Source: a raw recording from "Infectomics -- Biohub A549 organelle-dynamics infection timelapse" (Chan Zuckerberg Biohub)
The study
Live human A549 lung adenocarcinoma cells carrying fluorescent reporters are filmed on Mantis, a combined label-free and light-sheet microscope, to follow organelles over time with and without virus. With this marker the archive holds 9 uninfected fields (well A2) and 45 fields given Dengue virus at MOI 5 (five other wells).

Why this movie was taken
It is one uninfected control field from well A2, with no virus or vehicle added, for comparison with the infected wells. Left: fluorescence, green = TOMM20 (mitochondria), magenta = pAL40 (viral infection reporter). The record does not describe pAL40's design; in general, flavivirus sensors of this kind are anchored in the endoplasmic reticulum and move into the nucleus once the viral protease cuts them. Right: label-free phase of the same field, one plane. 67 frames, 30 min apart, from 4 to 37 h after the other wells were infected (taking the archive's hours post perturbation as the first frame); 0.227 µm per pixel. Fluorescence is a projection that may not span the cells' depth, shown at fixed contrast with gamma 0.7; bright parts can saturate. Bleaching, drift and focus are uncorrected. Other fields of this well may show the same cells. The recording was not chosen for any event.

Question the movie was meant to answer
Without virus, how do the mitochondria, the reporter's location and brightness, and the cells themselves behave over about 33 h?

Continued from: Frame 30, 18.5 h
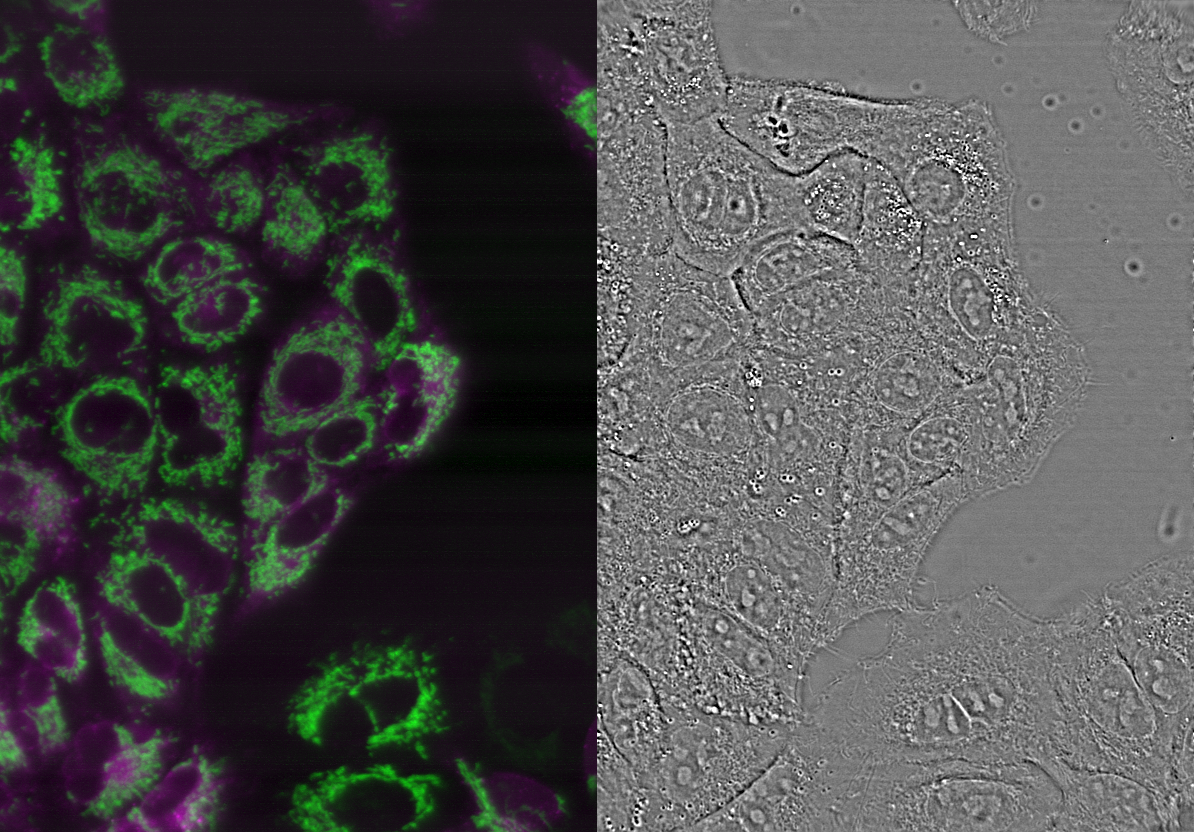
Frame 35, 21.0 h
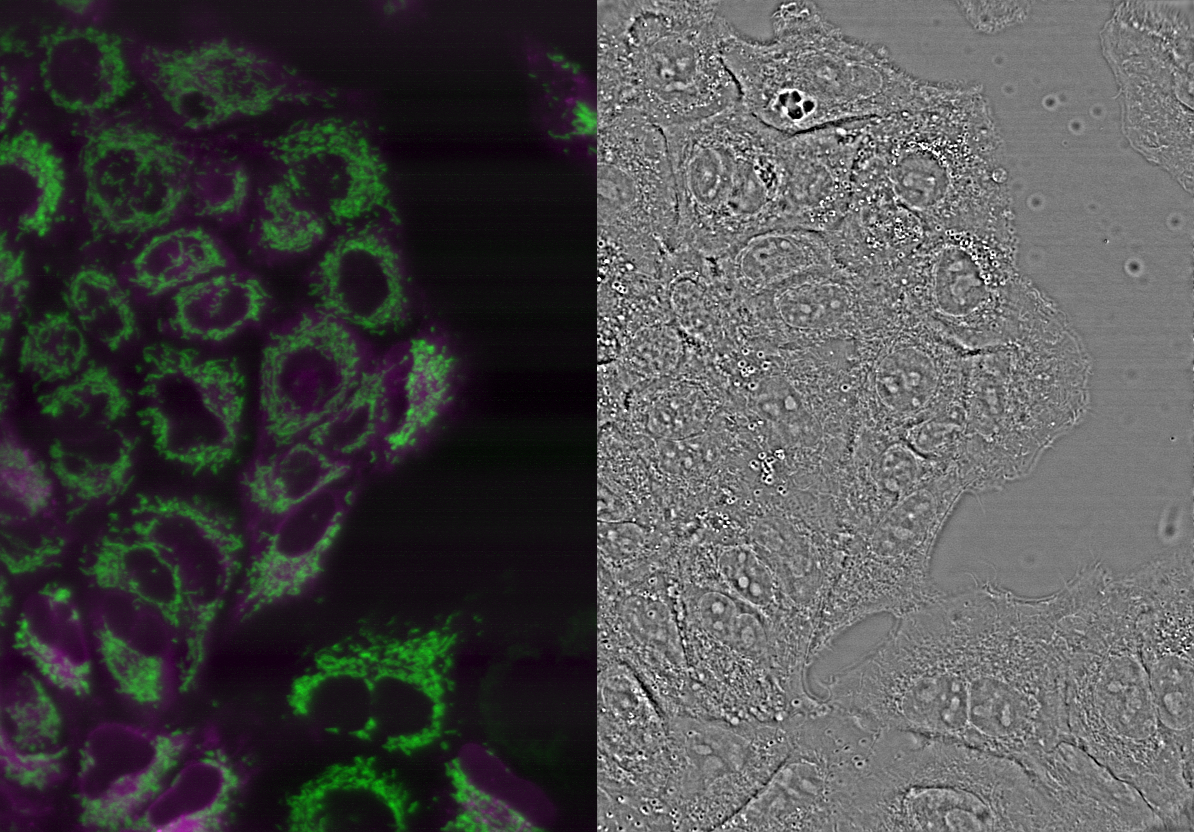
Two neighbouring cells in the middle of the main island divided in quick succession. In the lower one, TOMM20 threads cut across its nuclear space at 19.5 h while it was still flat, probably as prophase microtubules indented the nuclear envelope or mitochondria slid over it. By 20.0 h it was a sphere with retraction fibres, and by 20.5 h two flattened daughters. The upper one had lost its nuclear void by 20.0 h and was pinched into two bright-rimmed lobes at 20.5 h, the first clear view here of cytokinesis. By 21.0 h its daughters were flat, with mitochondria around each nucleus and no nuclear pAL40 enrichment.

The islands' junction has strengthened: the trapped pocket has narrowed to a slit, and a cell beside it has drawn mitochondria into a tail toward the contact. The upper-edge cell has pushed its taut margin outward. The cluster of small bodies inside it had gathered into one round body by 20.0 h and was lobed again at 21.0 h. Its core is dark in phase, unlike the dense, bright nucleoli, and excludes mitochondria, so it is probably a fluid-filled vacuole that fuses and divides, though engulfed debris is not excluded. The neighbouring island's paired nuclei still share one mitochondrial cage, favouring binucleation.

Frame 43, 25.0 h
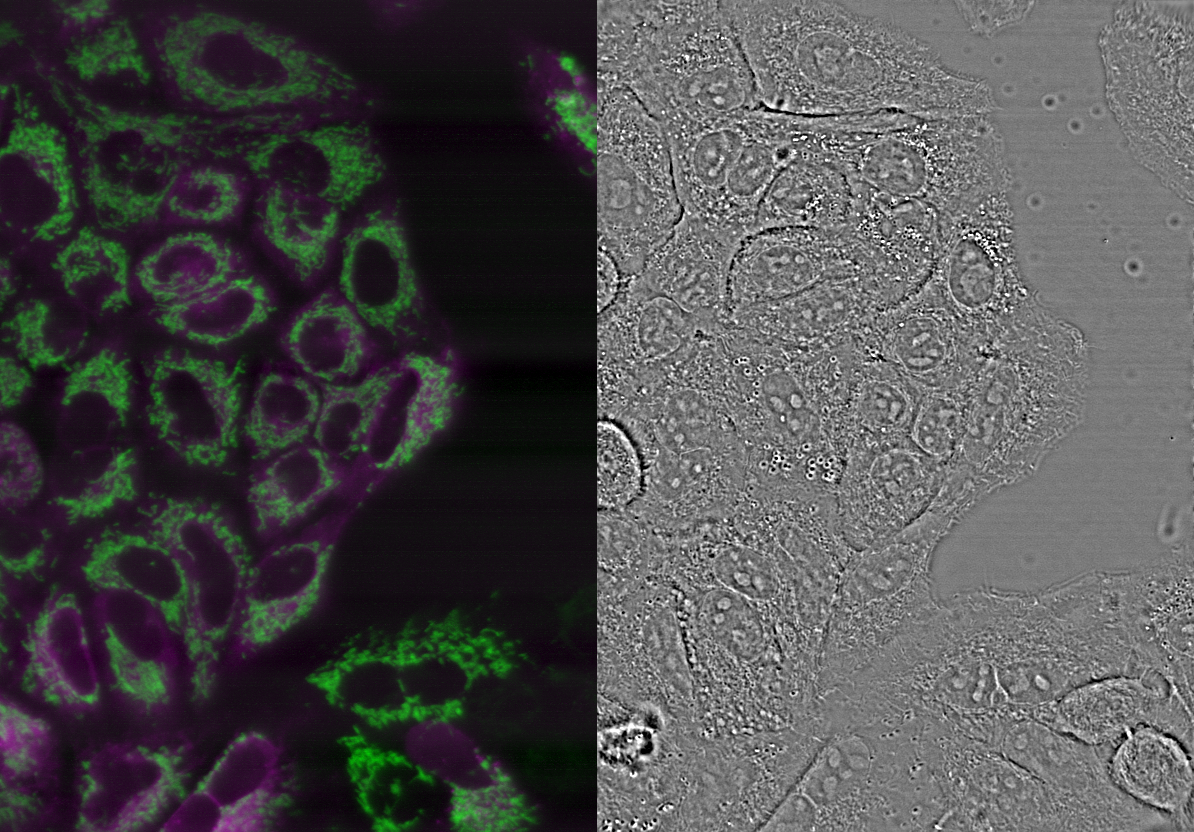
The joined sheet is still proliferating. A large cell behind the right-lobe daughters rounded at 23.0 h, its mitochondria scattered through the body, and was two cells by 23.5 h; at 25.0 h TOMM20 again cages each nucleus. Diffuse pAL40 crossed its nuclear region from 21.0 h, two hours before rounding, probably from overlying cytoplasm.

A pAL40-bright cell of the neighbouring island differs: an even, puncta-free signal fills its nuclear outline, about two thirds as bright as the perinuclear reporter at 23.5 h and clearly above the thin cytoplasm around it. A little unanchored reporter may be entering this nucleus without virus, so weak nuclear signal alone is poor evidence of infection.

In the neighbouring island, a TOMM20-dim cell showed two parallel bands, probably anaphase chromosomes, at 24.5 h, and two daughters are respreading. A TOMM20-bright cell rounded with blebs at 23.5 h but has flattened, favouring mitotic exit over death. A cell at the lower corner, flat at 23.5 h, was granular and contracted at 24.0 h and is lobed and refractile now; it could be either.

The upper-edge cell's dark-cored body shrank and vanished, and one in the cell below shrank to a dot, consistent with vacuole emptying or digestion. The islands' trapped pocket has closed.

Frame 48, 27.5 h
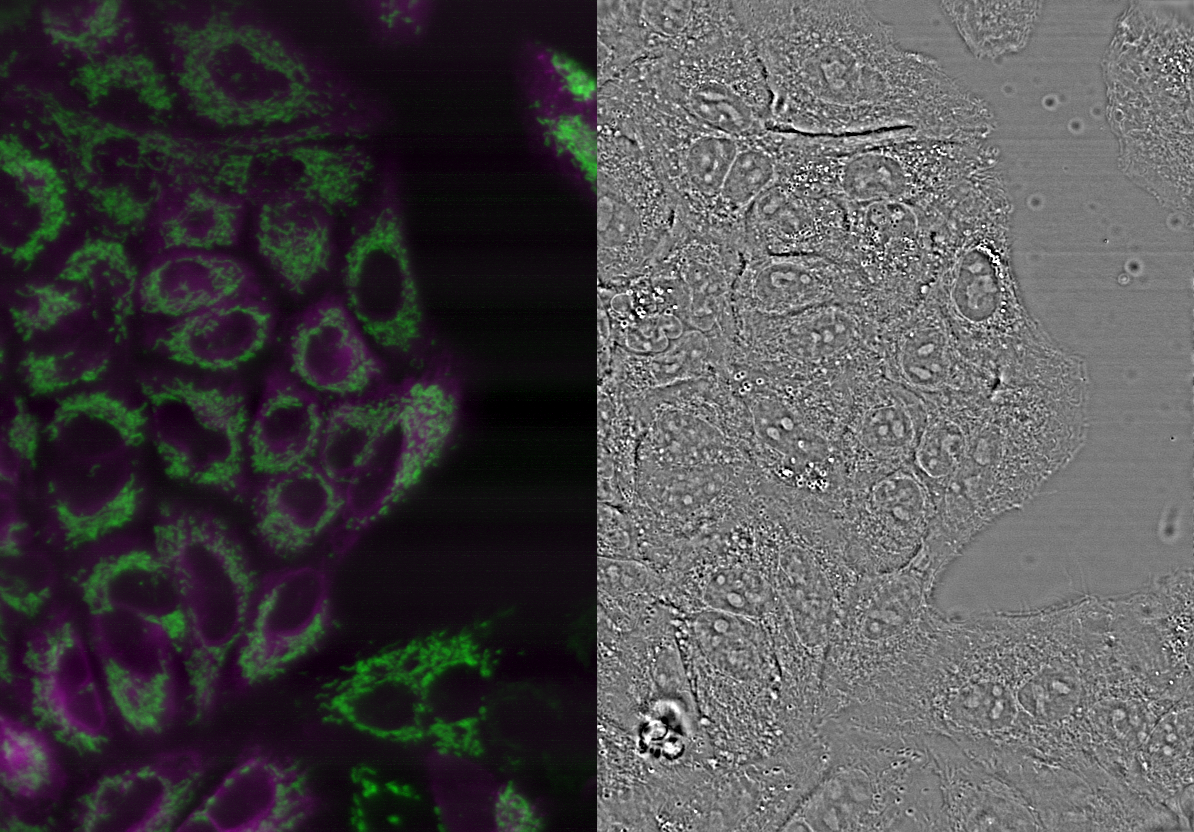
The sheet spends this interval recovering from earlier divisions, with no new rounding clearly visible in the main island. The neighbouring island's bright-rimmed daughters had flattened by 25.5 h and now have clear nuclei, supporting the anaphase reading. Two rounded cells cut off beside the main island became granular and uneven, one by 25.5 h and the other by 26.0 h. Both then spread, so mitotic exit is likelier than death, though no division was seen.

The lobed cell at the lower corner did not recover. It stayed refractile and became more compact as it shifted inward, while mitochondrial networks nearby remained threaded. It is probably an apoptotic remnant lying on the sheet, so isolated death can occur without virus.

In the mid-sheet pair of facing nuclei, mitochondrial caps at opposite ends have extended along the flanks into a nearly continuous ring, suggesting binucleation or closely abutting sisters. The pAL40 signal over the nucleus in the neighbouring island has dimmed but still follows the nuclear outline; it remains below the perinuclear reporter, so neither cleavage nor overlying cytoplasm is shown. At the lower corner, a cell with a pAL40-bright mass mixed with mitochondria, hence cytoplasm rather than nucleus, has come to stand out.

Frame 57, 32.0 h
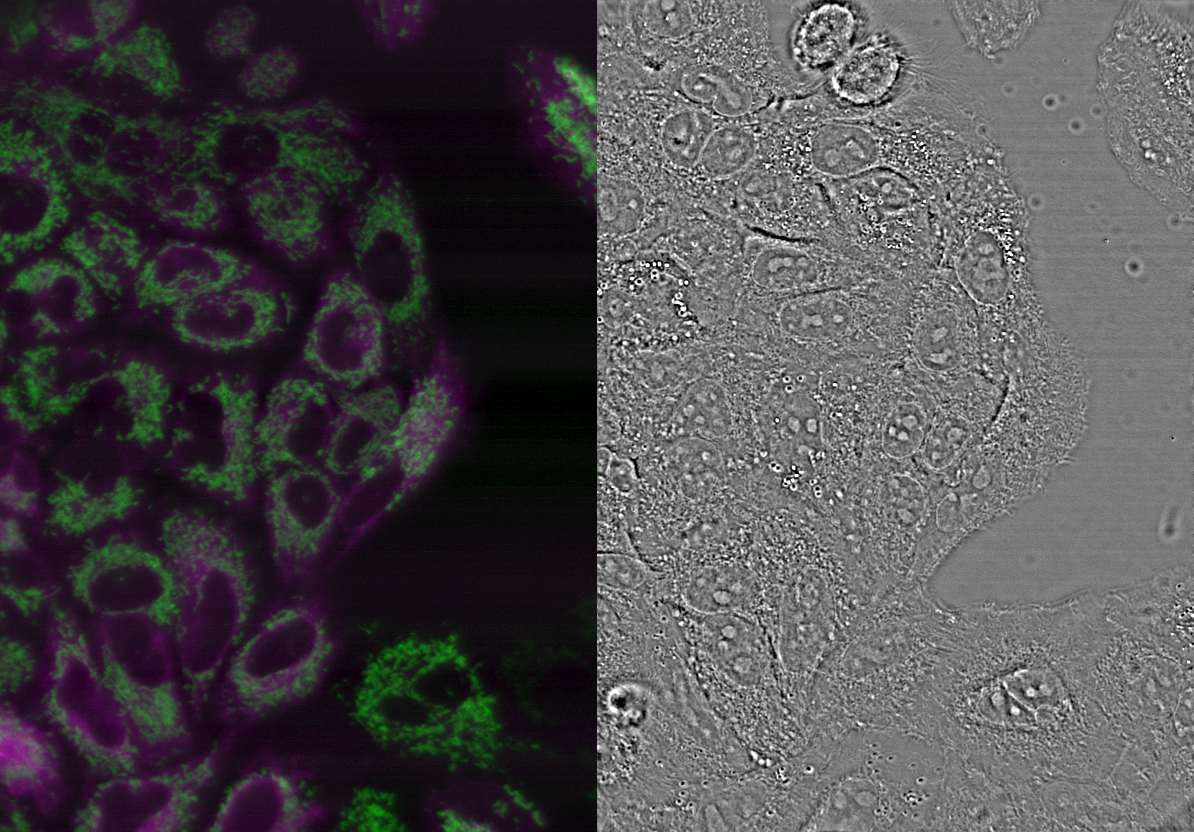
The large upper-edge cell has divided. It was still flat, with mitochondria around its nucleus, at 31.0 h; by 32.0 h two touching, bright-rimmed daughters stand in its place, trailing retraction fibres across its former footprint. Both received scattered mitochondria. The long dark contact below it has largely gone, supporting a border with a spread, overlapping neighbour.

In the neighbouring island, the paired-nuclei cell had drawn its elongated mitochondrial network into a compact cage by 31.0 h. By 32.0 h TOMM20 shows shorter rods encroaching on smaller nuclear spaces, while phase borders sharpen; it may be contracting or approaching mitosis.

The mid-sheet pair's mitochondrial ring reopened into separate clumps by 28.0 h, so my earlier hint of binucleation there was weak. The probable apoptotic remnant has broken up: two refractile pieces had separated by 29.0 h, and they have since drifted to the edge of the field, where some may be out of view. None has recovered.

pAL40 outlines several nuclei but is not enriched within them, consistent with uncut reporter in nuclear-envelope or perinuclear ER membranes.

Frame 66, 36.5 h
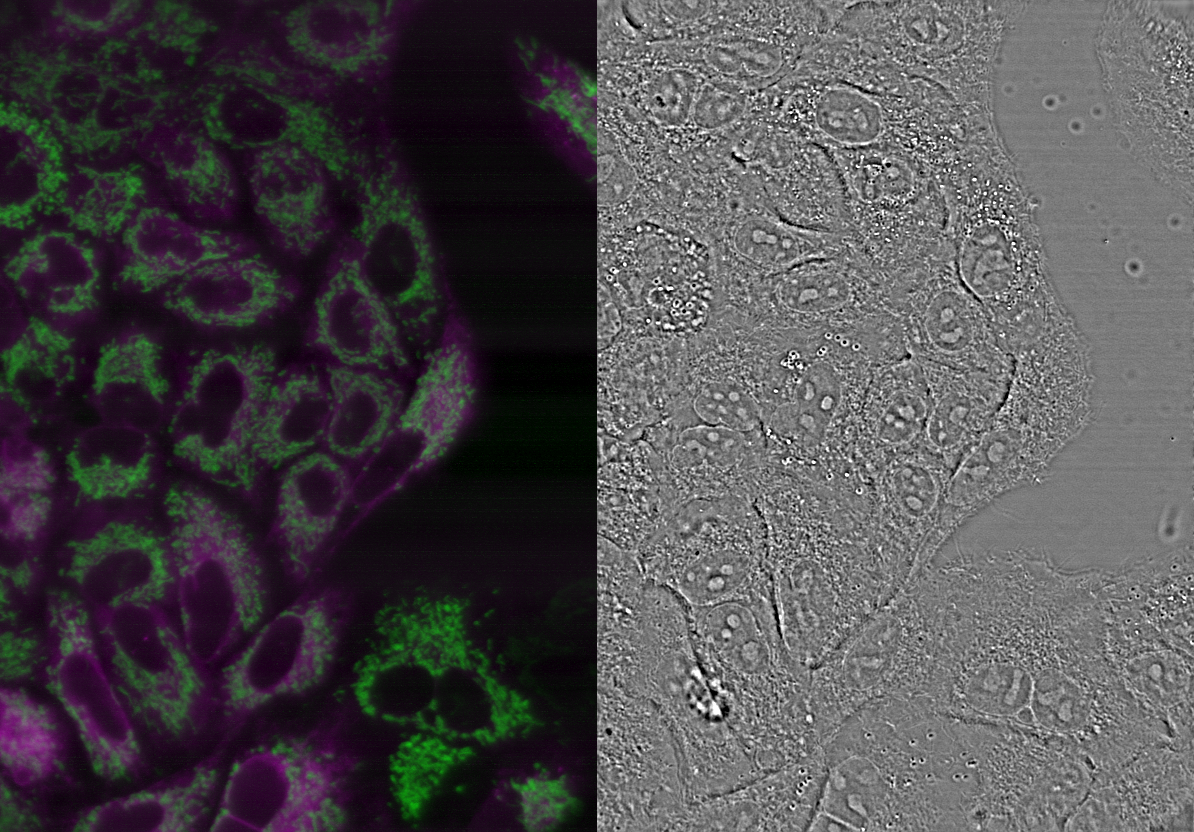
The upper-edge daughters have rejoined the sheet. They had lost their mitotic rims by 33.0 h, and as the last one flattened over the next two hours they came to form a broad margin; TOMM20 now surrounds a nuclear space there. Proliferation may continue in the neighbouring island, where a cell cut off by the frame was rounded with retraction fibres at 34.5 h and had flattened by 35.5 h, so mitosis is probable.

The neighbouring paired-nuclei cell did not go on to divide. It stayed compact with sharp borders until about 34 h, then flattened by 35.0 h, and its mitochondria have spread again around two round nuclei separated by a thin thread. Its earlier compaction was therefore probably reversible contraction, not approaching mitosis; binucleation remains likely. Its island's margin has advanced, partly filling the notch between the sheets.

The pieces of the probable apoptotic remnant moved back inward by 33.0 h, lay scattered at 35.0 h and clustered again by 36.0 h, suggesting that living cells carry them. Neighbouring mitochondria remain threaded.

One reporter-bright cell at the lower edge shows pAL40 haze over its nucleus, but not above its cytoplasm, so overlying ER or cytoplasm is a likelier explanation than cleavage. Late in the uninfected recording, proliferation and contact remodelling have not produced general mitochondrial fragmentation or widespread nuclear reporter.

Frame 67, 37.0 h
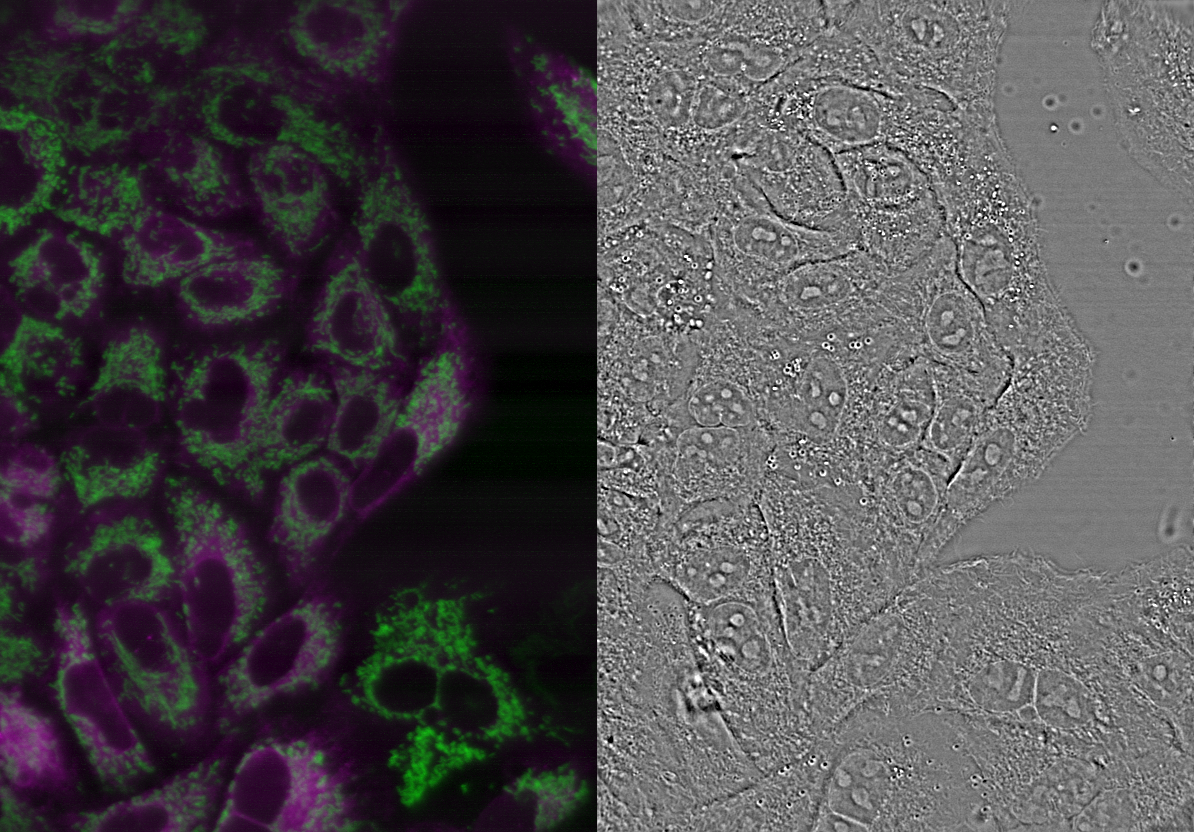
The sheet ends the recording still rearranging its contacts, with no new mitotic rounding clearly visible. In the upper interior, cell borders have sharpened together into dark arcs around several nuclei, consistent with another cycle of tension or overlap, and the large granules ringing one nucleus near the left edge have gathered to one side. The neighbouring island's margin has smoothed where it meets the main sheet.

Mitochondria follow these adjustments without fragmenting: long threads run beside one lower nucleus, probably along microtubules. The paired nuclei remain within one network. The apoptotic remnant has lost much of its refractility and now trails a streak, suggesting further breakdown or movement out of focus.

The pAL40-bright masses at the left edge are little changed over this half hour and stay mixed with mitochondria, as cytoplasmic reporter should. Across 33 h without virus, then, cells divide, move and occasionally die, while mitochondria reorganise reversibly and reporter level varies between cells. Some nuclei carry transient haze and one carried a faint, lasting fill, but none showed reporter enriched above the perinuclear cytoplasm.

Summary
The A549 sheet couples growth, adhesion and organelle positioning. Cells pull in and round up to divide, respread, and rearrange contacts with their neighbours, while mitochondria redistribute with cell shape, probably along microtubules. Divisions were seen from 6.0–6.5 h to 32 h, with clustered rounding at 15.0 h and cytokinesis caught at 20.5 h; a cell at the edge of the field rounded as late as 34.5 h. Rounding to respreading usually took about an hour. Mitochondria changed from threaded perinuclear networks to short scattered rods, reached both daughters, and re-formed cages or one-sided masses.

The two islands first touched at about 11.0 h, low in the field, and a second contact at 18.0–18.5 h trapped a pocket between them, still open at 21.0 h and closed by 25.0 h. Sharp phase arcs repeatedly formed and faded at contacts, probably through overlap or tension. One cell at the lower corner contracted at 24.0 h and probably died; its remnant was in pieces by 29.0 h. Open substrate fell from roughly 38% of the field at 4.0 h to 14% at 37.0 h.

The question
This movie answers the question partly. Without virus, most cells stay attached, divide and migrate; death appears rare. Mitochondria rearrange reversibly and shorten during mitosis, without general fragmentation (4.0, 6.0–7.5, 12.5 and 21.0 h), although some look more granular at 37.0 h. TOMM20 signal falls to about a third. Two other uninfected fields and one infected field of the plate also dim, and some of the ups and downs coincide, so bleaching and imaging conditions probably explain much of it.

pAL40 stays mainly cytoplasmic or perinuclear and outlines many nuclei, as an uncut ER-anchored reporter would (a similar dengue sensor moved into nuclei only in infected cells, PMC9640912). It dims until about 16 h, then holds steady. Mitotic mixing (8.5 h), haze over nuclei (21.0–25.0, 36.5 h) and one cell's faint nuclear fill (about 15–35 h) could mimic weak activation, but none exceeds the perinuclear cytoplasm. Bright, smooth, mitochondria-free areas the size of nuclei, absent here after 4.0 h in the times sampled, number about 30 by 13 h and about 40 by 25 h in one infected field (well A3). One field cannot give death or division rates.

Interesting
1. Two adjacent nuclei in the neighbouring island, next to where a cell rounded at 6.0 h, stayed together from about 9.5 to 37.0 h within a shared mitochondrial network. They could mean failed cytokinesis. The line between them ends in a fork that follows the two nuclear outlines and is not seen to reach the cell margin, so it looks more like apposed nuclear envelopes than a cell border. Binucleation is likely, though long-abutting sisters remain possible; membrane and DNA labels would decide.

2. That undivided pair lost TOMM20 signal about as fast as the dividing sheet: both fell to roughly half between about 11 and 37 h, the pair merely starting brighter. Dilution by division is therefore not needed to explain the dimming; bleaching is simpler. Confidence is moderate, with one pair and few saturated pixels. Fields imaged at matched and reduced light dose would test it.

3. The right-lobe daughter kept its mitochondria toward the free edge from 7.0 h and apparently to 37.0 h, suggesting lasting front–rear polarity that could supply local ATP. The pattern is fairly secure, its identity late on and the function less so. Centrosome labelling, nocodazole and closing the open space would test this.

